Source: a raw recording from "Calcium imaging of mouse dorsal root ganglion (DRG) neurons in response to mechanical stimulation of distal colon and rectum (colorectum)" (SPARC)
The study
The authors image ganglia from T12 to S1, still connected to the colorectum ex vivo, to map where colorectal sensory neurons lie and which mechanical and chemical stimuli they respond to.

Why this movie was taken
It is one of many recordings made ganglion by ganglion, not chosen for its content, and may be uneventful. It shows an L5 ganglion from a zymosan-group mouse (sex and age not given). VGLUT2 sensory neurons express GCaMP6f (brighter when calcium rises); only a small share of a ganglion's neurons serve the colon. The stimulus, inferred from the file name, is probably graded distension (steps from 15 to 60 mmHg); onset times are not recorded. Left: widefield fluorescence, reduced in size. Right: the same field, aligned, showing each spot's rise over baseline relative to its surroundings (black none, white 7%), lightly smoothed in space and time. The right panel hides field-wide changes; focus shifts, movement or debris can light it up, and rings or crescents during shifts are probably dust. There are 175 frames, one kept in 7 of 1225, so brief events may be missed. No time stamps or scale; complete recordings of this series last about 30 to 35 s.

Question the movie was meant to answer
Do any neurons in this ganglion change their calcium signal during the recording, and if so which, when and for how long?

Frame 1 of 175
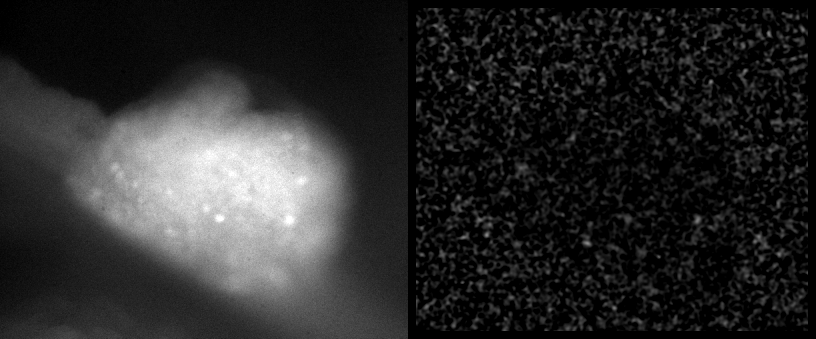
This L5 dorsal root ganglion packs together the cell bodies of sensory neurons, each sending one branch to a peripheral target and another to the spinal cord. In a colorectal afferent, stretch of the gut wall opens mechanically gated channels in the nerve ending. If spikes follow, they travel up the axon and invade the soma, where voltage-gated channels admit calcium and GCaMP6f brightens. The probable graded distension therefore asks which somata here are wired to the colorectum, and how strongly and how long they fire. In mice most colorectal afferents sit in thoracolumbar and lumbosacral ganglia on either side of L5, so few responders, or none, would be unsurprising. Zymosan is used to sensitise these afferents, but one ganglion cannot show that effect.

At the start the ganglion appears quiet. Its neurons blend into a diffuse glow of out-of-focus VGLUT2 cells, continuous with a dimmer nerve or root at one end. A few somata stand out, two brightest in the lower half and a small cluster near that nerve; they may express more GCaMP6f, hold higher resting calcium or lie nearer focus. Their brightness alone is not firing: the change map shows mostly fine noise, and its faint specks do not yet establish a response in any neuron.

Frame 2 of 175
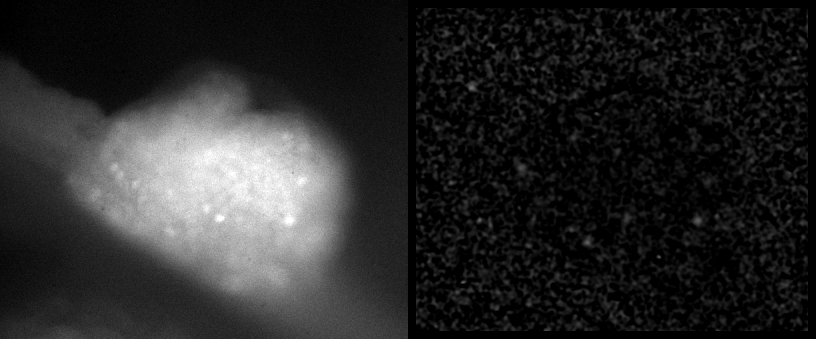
No neuron shows a convincing calcium rise over this interval, roughly 0.2 s if the recording has the usual length, so the ganglion still looks unstimulated or unresponsive. Both bright lower somata and one cell in the cluster near the nerve coincide with very faint spots on the change map. Two of these, the cluster cell and the bright soma farther from the nerve, were already faintly marked at the start, so they are probably not pure noise.

These cells may sit slightly above their own baseline, from residual calcium or low-rate firing. However, a small focus or position change, or early bleaching, would also show most at the brightest cells. Similar faint spots, one near the ganglion's lower margin and one at the nerve edge, match no obvious soma, which argues for caution. Sustained growth in one cell would point to firing. The general drop in speckle is noise, not neurons falling silent.

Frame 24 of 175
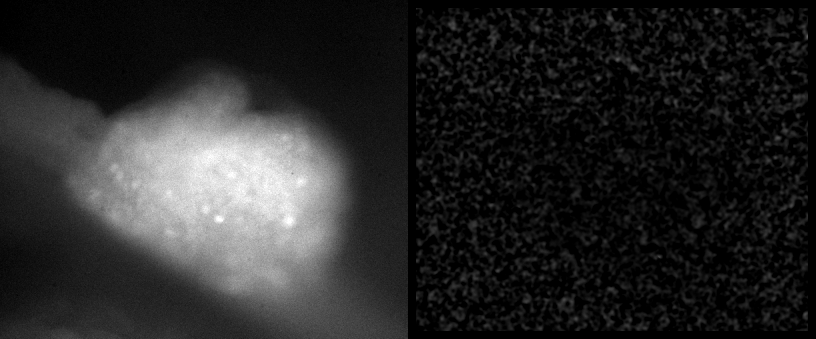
No neuron mounts a strong calcium response over this interval, roughly 4 s if the recording has the usual length. The faint signals at the bright somata and the cluster cell drop most in the first second or two and then keep sinking slowly instead of growing. They decline together, including the lower-margin one that matched no soma, which favours early bleaching or optical settling over firing. Residual calcium being cleared by pumps and buffers remains possible.

A weak, soft patch just below the upper lobe, on its nerve side, is the only new signal: it brightens from about frame 14 to 20, roughly a second, and a second faint spot lies in the notch beneath the lobe at frames 16 and 17. A deeper, defocused neuron firing a little could look like this, but both rises are within the flicker seen at many other places. Either distension has not begun, or these neurons serve other tissues or need higher pressure. A few isolated spikes could still go undetected here.

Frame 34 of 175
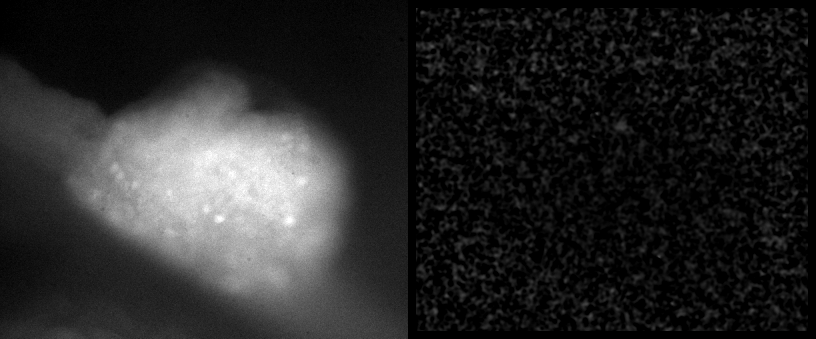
One or two neurons possibly fire briefly in this interval, roughly 2 s, although nothing is sustained. The first signal is a compact point in the lower ganglion, between the cluster near the nerve and the nearer bright soma. It rises by about 3% within two kept frames, peaks at frames 27 and 28, falls to about a third of its peak by 30 and lingers weakly to about 34. That quick rise and slower fade would suit a few spikes admitting calcium that the cell then clears. It is only about two thirds as wide as the bright somata, but wider than a dust speck, no dark speck marks the place, and the tissue is still at that moment, so a small neuron seems likelier than debris.

The second lies in the notch just below the upper lobe at frames 32 to 34, about as wide as a soma and strongest at 33. It too could be a short burst, in a deeper, defocused neuron. The ganglion shifts very slightly just then, however, so movement remains possible. The nerve-edge mark persists and is probably edge motion. The brightest somata show no rise, so nothing yet indicates the colorectal stimulus recruiting this ganglion.

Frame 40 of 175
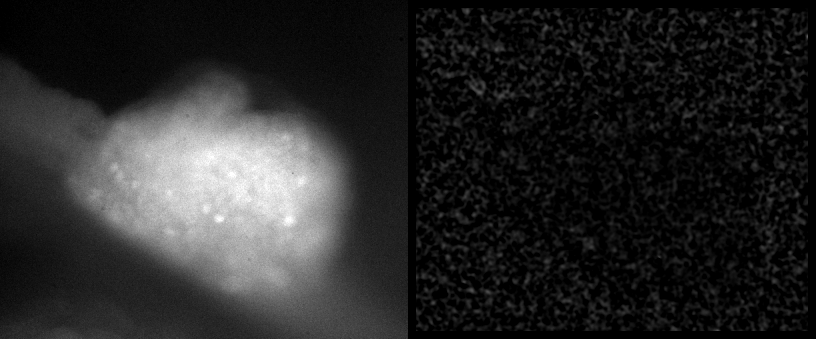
No neuron begins a calcium response over this interval, roughly 1.2 s. The soma-sized signal in the notch below the upper lobe is nearly gone by frame 35 and does not return, so it lasted about 0.6 to 0.8 s in all. That is short for a long train of spikes but reasonable for one or a few, because GCaMP6f decays within some tenths of a second. The ganglion stays slightly displaced until about frame 40 while the signal fades, which makes movement a weaker explanation than it seemed. A brief firing in one neuron there remains possible; a single event cannot settle it.

The only recurrent signal lies on the nerve's edge, outside the ganglion's packed somata. It weakens after frame 36 and reappears at frame 40 as a streak, as expected from a shifting tissue boundary. A faint spot in the lower ganglion at frame 40 does not exceed the flicker. The bright somata show no rise, so there is still no sign that colorectal afferents here have been recruited in number.

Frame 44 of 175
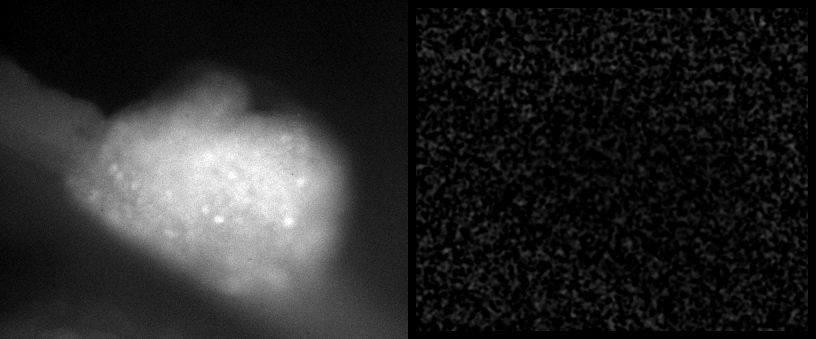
The ganglion stays quiet over this interval, roughly 0.8 s if the recording has the usual length: no neuron shows a calcium rise that outlasts the flicker. The faint spot in the lower ganglion at frame 40 does not persist, so it gives no support for a spiking cell there. The bright lower somata and the cluster near the nerve also keep their resting GCaMP6f signal.

The mark at the nerve's edge curls into a small partial ring at frame 41, then fades into the noise by frame 43. Because it lies outside the packed somata and has this shape, drifting dust now seems at least as likely as the edge motion I favoured earlier; neither implies nerve activity.

A quarter of the way through, the movie still cannot separate a stimulus not yet delivered from an L5 ganglion with few or no colorectal afferents in view.

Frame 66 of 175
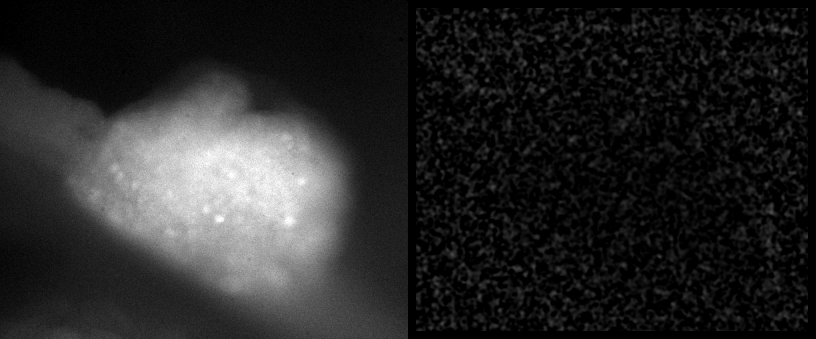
No neuron in the ganglion shows a calcium rise that clearly outlasts the flicker over this interval, roughly 4 s if the recording has the usual length. The bright lower somata and the cluster near the nerve show no rise. The compact point in the lower ganglion seen at frames 26 to 28 returns weakly at frames 53 to 55, at about half its earlier size. A small neuron firing once more would do this, but the rise is close to noise and only its repeated place makes it worth noting. A distension step strong enough to drive a train of spikes should load a soma for several tenths of a second, so a sustained response from a cell in focus would probably have shown here.

Two weak signals lie at tissue margins. The nerve-edge mark returns faintly around frames 48 to 51 and fades again. By frames 62 to 66, a diffuse brightening appears along or just outside the ganglion's margin farthest from the nerve. It follows the border and matches no soma, so slight tissue movement is more likely than firing. If the gut is being distended, it could be tugging the preparation, but this signal is too faint to mark stimulus onset.

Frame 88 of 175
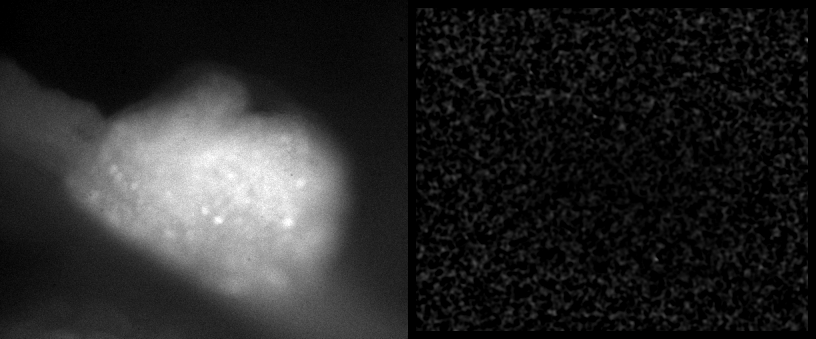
The ganglion's neurons stay at rest over this interval, roughly 4 s if the recording has the usual length. The bright lower somata and the cluster near the nerve show no rise on the change map, so nothing indicates a spike train large enough to load these cells with calcium. The diffuse signal at the far margin lingers around frame 70, then sinks into the noise, which fits slight tissue movement better than a response.

Two pinpoints, one just below the upper lobe and one in the lower ganglion, appear around frame 81 and again at frame 88. They are much smaller than a soma, and the lower one coincides with a dark speck, so dust moving relative to the aligned tissue is the likely cause. The somata also shift very slightly in the raw image. Distension could be pulling on the preparation, but drift would look the same. Halfway through, no colorectal afferent is identified here.

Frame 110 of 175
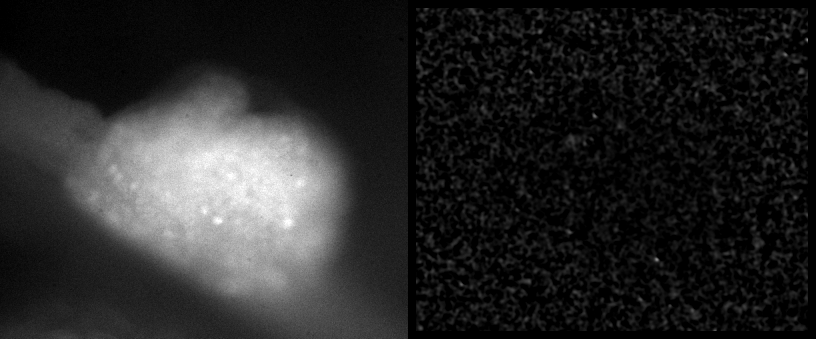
The ganglion's neurons stay at rest through most of this interval, roughly 4 s if the recording has the usual length, and only its last two kept frames offer anything to watch. At frames 109 and 110 a weak, soft patch, closer to soma size than the pinpoints, appears just below the upper lobe on the nerve side, where it had flickered faintly at frames 95 and 101. A fainter spot at 110 lies several soma widths away in the notch, at the same place as the brief signal of frames 32 to 34. Deeper, defocused neurons starting to load with calcium could look like this, but two frames cannot show it.

Movement is as likely a cause for the patch. At frame 106 the ganglion shifts by about a tenth of a soma's width, the largest shift so far, and the pinpoints under the lobe and in the lower ganglion sharpen together with new specks outside, where there are no neurons to fire. The tissue has moved relative to fixed dust. Distension could be tugging the preparation, but drift would do the same. The bright somata show no rise of their own, so no colorectal afferent is identified yet; a patch that changes while the ganglion holds its new position would favour firing.

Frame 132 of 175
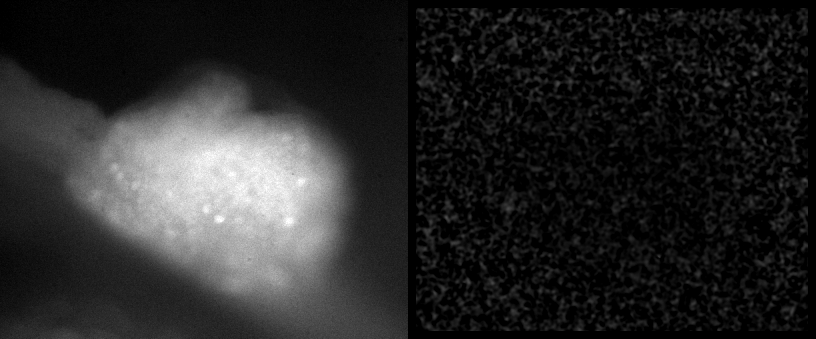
Two neurons probably fire here, each apparently twice, giving the most credible calcium responses so far. A compact signal mid-ganglion, just above the bright lower soma nearer the nerve, starts at about frame 111, peaks at 113, sinks close to baseline by 119, rises again to peak at 122 and fades through about 128. Its raw rise is about 3% each time. Two bursts of spikes about 1.5 to 2 s apart, each followed by calcium clearance, would explain this better than one slow decline. It is narrower than the bright somata, so it may be a small neuron. In the notch below the upper lobe, a second site brightens at frames 110 to 114 and more weakly at 122 to 124; it also lit up briefly at frames 32 to 34, which favours a neuron over chance. The softer patch on the nerve side of the lobe lasts from 109 to about 124 and could still be movement.

The ganglion stays displaced from frame 106 until about 129, and the dust pinpoints stay sharp throughout, while the two compact signals rise and fall twice. Displacement alone therefore explains them poorly. Near-coincident firing could reflect distension, but without an onset time I cannot call these cells colorectal. By 132 the ganglion has moved back and the pinpoints vanish; the bright somata never joined in.

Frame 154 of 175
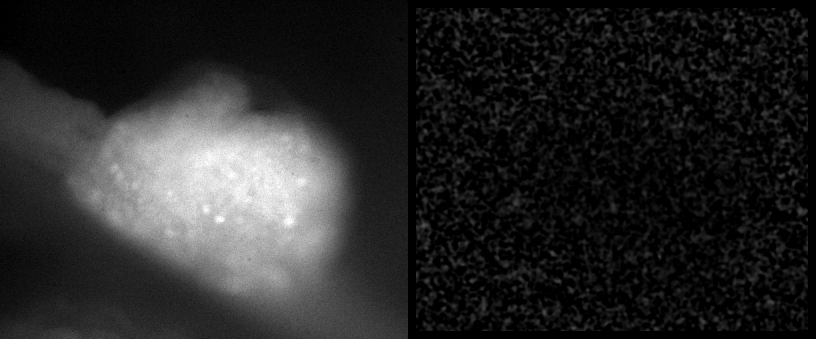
The neuron in the notch below the upper lobe probably fires again here, giving the clearest brief event in this interval. Its signal appears at frame 146 or 147, peaks at 149 about 5% above baseline, is still plain at 150 and is almost gone by 152: roughly a second, about as wide as a soma, and at the same place as at frames 32 to 34, 110 to 114 and 122 to 124. A short burst of spikes followed by calcium clearance fits well. Dust is unlikely, because the nearest pinpoint lies about three soma widths away and the ganglion is not shifting at that moment, although the lower dust pinpoint does return faintly.

A second, less convincing site lies at the nerve end, just inside the lower margin below the cluster. It climbs from about frame 130 to a peak at 138, is clear to 143, and weakens from 147 to 154. The climb takes about 1.5 to 2 s, slow for a single burst, and it begins as the ganglion moves back, when the whole border changes brightness. The compact part keeps growing after the ganglion has settled, more than the border beside it, so firing remains possible. The mid-ganglion responder stays quiet and the bright somata show no rise, so there is no sign of sustained, coordinated recruitment by distension.

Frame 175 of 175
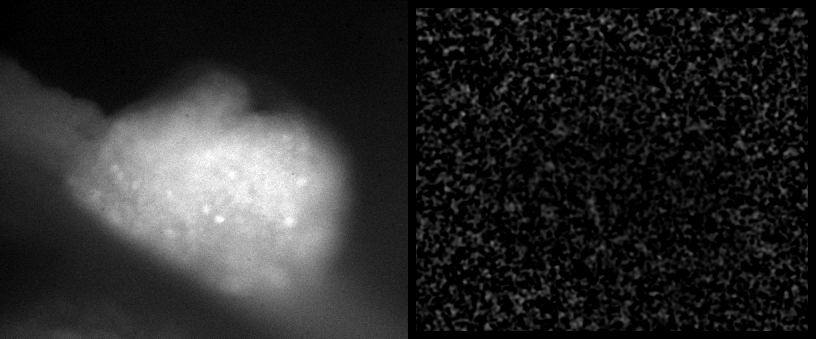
The neuron in the notch below the upper lobe probably fires once more at the very end: its soma-sized signal returns at frames 173 and 174, at about 3%, before the noisier last frame. It has now lit up briefly at one place several times, most clearly at frames 32 to 34, 112 to 114, 148 to 150 and 173 to 174. Repeated short events suit a cell that fires a few spikes at intervals, driven by its ending or spontaneously.

The possible responder at the nerve end, just inside the lower margin, strengthens at frame 157, nearly vanishes by 165, returns at 168, is broadest near 171, and is barely distinguishable at 175. Counting from frame 136, it waxes and wanes for about 6 to 7 s. Repeated bursts, each topping up somatic calcium before pumps clear it, could do this. At 171 the patch is wider than the bright somata, suggesting a defocused deeper cell, neighbouring cells, or slow movement at the margin.

A faint patch on the upper lobe at 165 and 171 barely exceeds the flicker, and the bright somata show no rise. Overall, the notch neuron and the mid-ganglion cell are the best candidates and the margin site is weaker; with stimulus times unknown, none can be called colorectal.

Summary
An L5 ganglion holds the somata of sensory neurons serving many tissues. In a colorectal afferent, gut stretch opens mechanically gated channels in the nerve ending, spikes invade the soma, and calcium entering through voltage-gated channels brightens GCaMP6f until pumps and buffers clear it. In a similar mouse preparation only 7 of 791 colorectal afferents (0.9%) lay in L5, all responding only to higher pressures [PMC6513768].

Times assume a 30 to 35 s recording. Most of the ganglion shows no detectable change. A compact point in the lower ganglion rose and faded at frames 26 to 34 (about 5 to 7 s). A soma-sized site in the notch below the upper lobe brightened for under a second or so at frames 32 to 34, 110 to 114, 147 to 151 and 173 to 174, and more weakly at 122 to 124. A mid-ganglion signal peaked twice, at frames 113 and 122 (about 20 to 24 s). A site near the nerve-end margin climbed from frame 130 and fluctuated to the end.

The brightest somata showed only faint early marks, which sank slowly. The ganglion sat displaced by about a tenth of a soma's width from frame 106 to 129.

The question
The movie answers this partly. Two sites probably respond. The notch neuron gives repeated short events, of which those at frames 32 to 34 and 112 to 114 coincide with the start or middle of small displacements, but the strongest, at 148 to 150, does not. The mid-ganglion cell gives two rises of about 3% at frames 111 to 128, for about 3 s in all, while the displaced ganglion and its dust pinpoints held steady.

The lower-ganglion point is possibly a single brief response, with a near-noise return at frames 53 to 55. The margin site (frames 136 to 171, about 6 to 7 s) is possible too, but its slow climb began as the ganglion moved back. The patch on the nerve side of the lobe (frames 109 to 124) is weakest. Without stimulus times, none can be called colorectal, and silence cannot be read as insensitivity to distension.

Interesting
1. The notch neuron fires briefly again and again, not in long steps. In an L6 recording from the same dataset, a cluster of cells brightened strongly in several epochs of some seconds each, as 5 s pressure steps would predict. Short, scattered events here could be a weakly driven afferent, a neuron serving another tissue, or spontaneous firing, which inflammation increases in L4 ganglia after paw injection [PMC11017743]. I am fairly confident of the events and unsure of the cause. Record at full frame rate with a synchronised pressure trace, without distension and with the nerve blocked, in several zymosan and control mice.

2. The brightest somata are not the candidate responders. Resting brightness may reflect GCaMP6f expression, focus or raised resting calcium, possibly in unhealthy cells, rather than recruitment. Parts of them are saturated in the image, so a small rise could be hidden, though their unsaturated rims show none clearly separable from movement. Depolarise with high potassium at the end to test viability and reporter range, and trace colorectal neurons retrogradely.

3. The ganglion moves and returns. Distension could be tugging it through attached nerve and tissue; drift is as likely. Confidence is low. Active gut contraction is perhaps less likely, as the similar preparation was bathed in nifedipine [PMC6513768], which relaxes smooth muscle but also blocks L-type calcium channels and could shrink somatic signals. Compare tracked ganglion position with the pressure trace.

